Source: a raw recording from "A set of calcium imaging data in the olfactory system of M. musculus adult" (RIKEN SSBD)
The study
Two-photon GCaMP imaging in living adult mice, at several stages of the olfactory system (sensory neuron cell bodies, their axon terminals in glomeruli, mitral/tufted cell dendrites and cell bodies), comparing activity during nasal airflow and during odors at several dilutions.

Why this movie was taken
It is one trial of a series that also includes an increased-airflow trial; nobody chose it for what it shows. It films olfactory bulb glomeruli, signal inferred to be mitral/tufted cell dendrites; GCaMP variant not recorded. Odor: amyl acetate 1:2000, inferred from the file label. Artificial sniffing, one cycle per 0.6 s (inferred). Odor times are not recorded; onset at about 43 s is inferred from sampled trials of the series, offset unknown. Both panels show the same 505 x 24 µm strip. Top: fluorescence (gray). Bottom: dF/F against the 36-41 s mean: black no change, red +30%, yellow +80%, white +150% or more, blue -25%, cyan -50%. 253 frames, 0.111 s apart, each the mean of 3 scans, 36.0-63.9 s of a 70 s recording. No motion or bleaching correction, so movement can mimic signal; detector offset not subtracted.

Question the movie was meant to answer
Does fluorescence along the strip change around the odor period, where and when, and does it vary with the sniff cycle?

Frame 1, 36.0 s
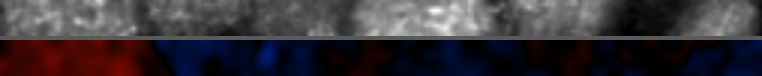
The strip crosses a row of olfactory bulb glomeruli, where axons of sensory neurons expressing the same odorant receptor release glutamate onto the apical dendritic tufts of mitral and tufted cells. GCaMP, inferred to be in those tufts, reports the calcium that enters through synaptic receptors and voltage-gated channels, while periglomerular and short-axon cells shape the output by inhibition. In other work, airflow alone can drive some glomeruli, because many sensory neurons also respond to mechanical stimulation. The trial therefore asks how amyl acetate, expected near 43 s, changes activity already paced by the 0.6 s artificial sniff.

Before odor, the bulb is not uniformly quiet. The tufts of the glomerulus at one end of the strip sit modestly above their own baseline mean, by roughly 10% on average, and the rise fills a patch about 90 µm wide that stops near the dim border with its neighbour. That fit to a single glomerulus suggests shared input, perhaps one phase of a sniff-locked rhythm, though spontaneous activity or a small focus shift could also do it. The adjacent tufts are slightly below their means, and the brightest glomerulus is near baseline, so its brightness probably reflects more indicator or denser tufts rather than current activation.

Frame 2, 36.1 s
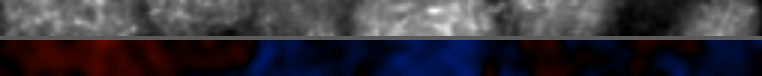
The tufts in neighbouring glomeruli appear to be changing out of step, but by so little that one 0.11 s step cannot establish a rhythm. Calcium in the end glomerulus is subsiding toward its mean, from roughly 10% above to about 6%, while the adjacent tufts go from about 3% below their mean to slightly above it. The elevated zone now covers two glomeruli, which weakens the earlier suggestion of input private to one. Meanwhile the tufts of the brightest glomerulus slip to about 6% below their mean.

If these shifts are real, each glomerulus may be at a different phase of the sniff. In other work, glomeruli differ in their preferred phase because receptor input arrives at different delays and local inhibition shapes tufted and mitral cells differently. A small focus shift or noise could do the same, although the dendritic texture has not visibly slid sideways. A repeat every 0.6 s, five to six frames, would favour sniff locking.

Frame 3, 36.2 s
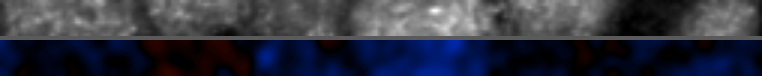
Calcium is still falling in the tufts of the two most active glomeruli, so part of the strip appears to be heading into a trough between inputs. The end glomerulus has dropped from roughly 10% above its mean to slightly below it in 0.22 s, and the brightest one has sunk further, to about 9% below. The second glomerulus still holds a weak, patchy elevation of about 2%, as if it lags its neighbour by about one frame, and the others barely change.

Tufts in the brightest glomerulus dim with their texture in place, which argues against sideways movement but not against a focus change. A fall this quick is plausible if receptor-axon glutamate release has paused and calcium is being pumped out, with a fast GCaMP following. Dipping below the mean need not signal active inhibition, because a baseline averaged over many sniffs would lie between peaks and troughs. A rebound within the next few frames would support sniff pacing.

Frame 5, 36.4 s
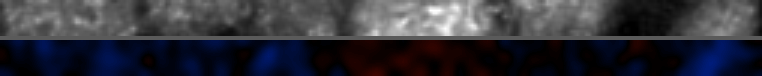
Calcium is rising again in the tufts of the brightest glomerulus while its neighbours stay low, so the predicted rebound has come, but in one glomerulus first. Its tufts climb from about 9% below their mean to roughly 3% above, with most of the gain in the last 0.11 s. The increase fills the glomerulus with little spread past its borders, as expected if its receptor axons have released a fresh pulse of glutamate onto the tufts they share.

The end glomerulus reached its low, about 7% below its mean, one frame after the brightest one and has only begun to recover. The second glomerulus has lost its elevation, and the tufts at the far end of the strip remain about 7% below their mean. The earlier trough therefore looks more like staggered lows. Such selectivity makes a uniform focus shift less likely, though tissue can move unevenly. Sniff locking remains probable but untested until this rise repeats near 37.0 s.

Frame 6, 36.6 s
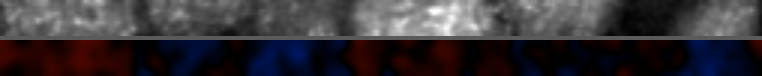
Calcium has returned to the tufts of the end glomerulus. They climb from about 7% below their mean at 36.3 s to about 5% above it, still rising and roughly half as high as at 36.0 s, 0.56 s earlier. That interval is close to one artificial sniff, so this is the first recurrence to support sniff locking, though a single repeat could still be chance. The rise fills the glomerulus and stops at the dim border with its neighbour, which favours shared receptor-axon input and restores the reading of a glomerulus-specific signal.

The brightest glomerulus rose slightly earlier and now holds a patchy elevation of about 3%, so the two appear offset by about one frame. Differences in receptor-axon timing or periglomerular inhibition could produce such a lag. The second and third glomeruli remain slightly below their means, and the tufts at the far end are still about 4% low but recovering. A uniform focus shift would not readily produce this sequence, although uneven tissue movement paced by breathing still could.

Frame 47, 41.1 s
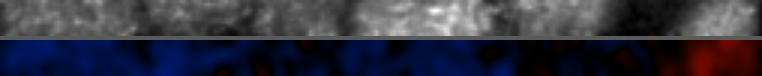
Before the inferred odor onset, the bulb keeps a steady sniff-length rhythm while the resting calcium of individual glomeruli drifts. Tufts of the brightest glomerulus swing about 12% from trough to peak every 0.6 s, and those of the end glomerulus follow by about one frame, as near 36.5 s; in the latest cycle the end one climbs from 8% below its mean to 6% above and falls back to 7% below. Repetition over many cycles with a constant lag makes sniff locking likely, with a delay probably set by receptor-axon timing and local inhibition. Far-end tufts cycle more weakly, nearly opposite to the brightest glomerulus. The third rises only irregularly, and the fifth hardly cycles at all, so the rhythm is not a brightness change shared by the whole field.

The slower change is different: far-end tufts, about 5-7% below their mean at first, now stay roughly 5-10% above, while the second glomerulus wanders between about 9% above and 10% below. Since no odor is expected yet, shifting spontaneous input or inhibition could explain this, but so could a local focus change; the tissue does not slide sideways measurably. An odor response must exceed both the rhythm and this wandering baseline.

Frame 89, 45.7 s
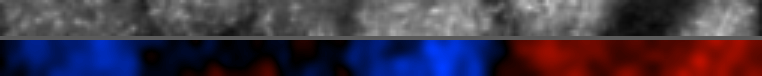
About a second after the inferred odor onset, receptor axons drive one glomerulus hard while two others lose calcium. Tufts in the fifth glomerulus, beside the wide dim gap, stay near their mean until 44.1 s, then climb within 0.4 s to about 95% above it on average at 44.5 s. They decay through 45% at 45.2 s to about 15% at 45.7 s. The jump far exceeds the earlier rhythm, so amyl acetate probably opened a burst of glutamate release here. The third glomerulus joins in the same frames, peaks near 28%, and is back at its mean by 45.7 s. Tissue in the gap beside the fifth rises about 25%, perhaps through processes of its neurons or out-of-focus light.

Tufts in the brightest glomerulus miss the sniff peak due near 44.3 s and sink to about 12-15% below their mean, and the end glomerulus falls to a similar level while still pulsing. Loss of airflow-driven receptor input could cause this, as could lateral inhibition through periglomerular and short-axon cells. Simultaneous rises and falls, with no measurable sideways shift, argue against uniform drift. A thin process at the second-third border also brightens locally from about 43.6 s, before the fifth responds. Far-end tufts rise to about 18% at 45.7 s, but they already wandered before odor.

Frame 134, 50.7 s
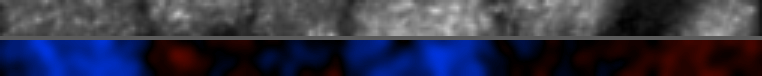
Odor-period drive to the fifth glomerulus fades over several sniffs. Its tufts pulse again to about 24% above their mean at 46.1 s and to about 15% near 46.9 s, then settle near their mean from about 47.7 s. Such shrinking, sniff-spaced pulses fit receptor axons that still release glutamate at each sniff but progressively less, through receptor adaptation or presynaptic inhibition; an early end of odor could also do it. In other mice, weaker glomerular responses after prolonged odor were traced mainly to adaptation of the sensory neurons (PMC4585128). The third glomerulus, whose response is over, sits up to about 8% low. Far-end tufts peak near 22% at 45.9 s, then fall to roughly 2-6%.

The end glomerulus still pulses, cycling between about 5% and 17% below its mean, so its lowered level does not mean its rhythmic input has been silenced. The brightest glomerulus holds a nearly flat level about 12% low with only a 4% ripple. Its depression has outlasted strong excitation of the fifth, so inhibition from the fifth alone is an incomplete explanation. A constant level, without visible sliding of the tufts, does not look like drift. In the second glomerulus calcium rises about 9% above its mean at 50.5 s and falls back within the sniff.

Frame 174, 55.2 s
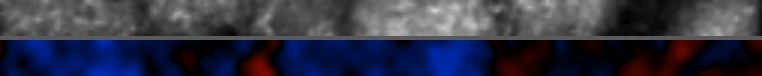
Sniff-paced input persists while no glomerulus shows an odor-sized response. In the end glomerulus, calcium sinks from about 9% below its mean to 17% below over roughly 0.3 s, then recovers in the last 0.11 s. This quick rise after a slower fall fits a brief pulse of receptor-axon glutamate followed by calcium clearance. Far-end tufts swing weakly in the opposite phase, but have lost their sustained elevation and now straddle their mean.

Tufts of the fifth glomerulus remain near their mean, so their earlier activation has not returned. The brightest glomerulus stays about 8-15% low, still with a weak sniff ripple, and the third is about 5-10% low.

The exception is a thin, forked process at the border of the second and third glomeruli, which flares and fades in place. Its brightest part brightens briefly near 51.9 s and again to about 40% above baseline at 54.4 s, then falls to about 15% by 55.0 s. Each episode lasts about a second or less, while neighbouring texture stays put. Intermittent calcium entry, perhaps spontaneous firing of one mitral, tufted or juxtaglomerular cell, is therefore more probable than a dendrite drifting into focus, though a small local focus change cannot be excluded.

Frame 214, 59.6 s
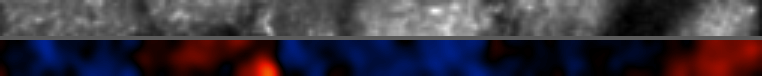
Sniff-driven calcium returns abruptly to the brightest glomerulus. Its tufts hold about 12% below their mean until 56.6 s, then rise to about 5% above by 56.9 s, and full-sized cycles of roughly 11% resume at once. The end glomerulus regains larger pulses from about 56.4 s, but its average stays about 5% low. It still peaks one to two frames after the brightest one: in the latest cycle it rises from 12% below its mean to 2% above after the brightest has peaked. This is the order seen before odor. Receptor drive resuming, or inhibition lifting, as the stimulus ends would explain so sharp a step; a slow focus shift would not.

The fifth glomerulus stays near its mean, with no rebound. The second builds to about 14% above its mean at 56.7 s as the others recover, then subsides to about 6%. Far-end tufts climb again, to roughly 9-15% above their mean, swinging opposite to the brightest glomerulus. Their earlier rise before odor makes slow wandering likely, although release from the stimulus could contribute.

The forked process flares for about a second around 56-57 s, fades, and brightens from about 15% to 45% at its peak in the last 0.5 s. Recurrence at this pace favours intermittent calcium entry over steady refocusing.

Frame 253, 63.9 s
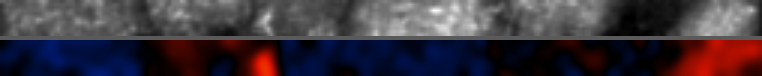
As the recording ends, the bulb's glomeruli are still cycling. Tufts of the brightest glomerulus peak about 6% above their mean in the last sniff, and the end glomerulus follows roughly one frame later, climbing from 8% below its mean to about 6% above before falling again. This keeps the order seen before odor and fits fixed glomerular differences in receptor-axon timing and local inhibition.

Far-end tufts do nearly the reverse, dropping from about 23% above baseline to roughly 7% and recovering to 20% within the last 0.8 s, so their slow elevation carries a rhythm close to antiphase. A preferred phase set by late input or by inhibition from sniff-driven neighbours is probable. Tilting tissue could also give opposite signs, but no matching sideways movement is measurable. The second glomerulus dips and recovers too, but its sniff rhythm is now weak and irregular.

The forked process flares near 59.9 s, to nearly 60% at its peak, fades to about 18% by 62.2 s, then flares again to about 45% at 63.1 s. Rise and decay in place, without sniff-by-sniff pulses, fit intermittent spontaneous calcium entry better than steady refocusing. The fifth glomerulus stays near its mean, leaving its transient, peaking at 44.5 s, as the clearest odor response of this single trial.

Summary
Receptor axons release glutamate onto mitral and tufted cell tufts in glomeruli, while local interneurons shape the response; GCaMP reports the resulting calcium. Before odor, tufts in the brightest and end glomeruli swing about 12-14% every 0.6 s, the brightest leading by about one frame, and far-end tufts cycle weakly in near-opposite phase.

At about 44.2 s the fifth glomerulus is strongly excited: its tufts average about 95% above their mean at 44.5 s, pulse more weakly at 46.1 and 46.9 s, and are near baseline from about 47.7 s. The third glomerulus rises to about 28% and recovers by 45.7 s. The brightest and end glomeruli fall about 12% below their means at the same time and stay there for roughly 12.5 s. The brightest recovers abruptly at 56.7-56.9 s, the end one partly from about 56.4 s. Amyl acetate probably acts throughout this period, although valve times are unknown, so excitation probably fades while odor persists. Far-end tufts wander slowly throughout.

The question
Largely answered for this trial. Fluorescence changes around the inferred odor period, with opposite signs in different glomeruli: brief excitation in the fifth (44.2 to about 47.7 s) and third (44.2-45.6 s), and sustained suppression in the brightest and end glomeruli (about 44 to 56.5 s). Far-end changes precede odor and remain ambiguous. Fluorescence varies with a 0.6 s cycle: during suppression the swing falls from about 13% to 4% in the brightest glomerulus and from about 14% to 9% in the end one, with the same one-frame lag. No airflow trace is shown, so sniff locking is inferred. Sideways movement stays well under a micron and the fifth hardly cycles before odor, so a shared motion artefact is unlikely, though local focus changes remain possible. Sizes are probably underestimates, because detector offset was not subtracted.

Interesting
1. Odor suppresses glomeruli that airflow excites. In the increased-airflow trial of the same strip, the brightest and end glomeruli rise to about 55% and 35% above their means from about 43.6 s, stay rhythmic, and drop at about 56 s; far-end tufts fall about 10% and the fifth barely responds. That shared time window supports a stimulus of roughly 12.5 s. Amyl acetate may reduce airflow-driven receptor input, or interneurons may inhibit these axons or tufts; in other mice, stronger excitation went with stronger suppression of other mitral/tufted glomeruli (PMC11908152). A lower airflow during odor delivery could also contribute. Suppression is fairly certain; its mechanism is not. Record airflow, image axon terminals and tufts together, then block GABA receptors locally.

2. The brightest glomerulus leads the end one by 0.12-0.14 s before, during and after suppression, and in the airflow trial too, where far-end tufts again cycle nearly opposite. Each glomerulus therefore seems to have its own sniff phase, and odor changes the size of the rhythm more than its timing here. Confidence is good for the lead and moderate for the opposition. Varying sniff rate would separate fixed delay from fixed phase; a calcium-insensitive marker would expose movement.

3. A forked process at the second-third glomerular border is already visible before odor and flares repeatedly, most clearly near 44.5, 54.4, 56.5, 59.9 and 63.1 s, for about 1-2 s each, fading between. Only the 44.5 s flare coincides with the third glomerulus's response. It shows no such flares in the airflow trial. Intermittent calcium entry in one neuron's process is probable; a local focus change is possible. Volumetric imaging with a structural marker would decide.

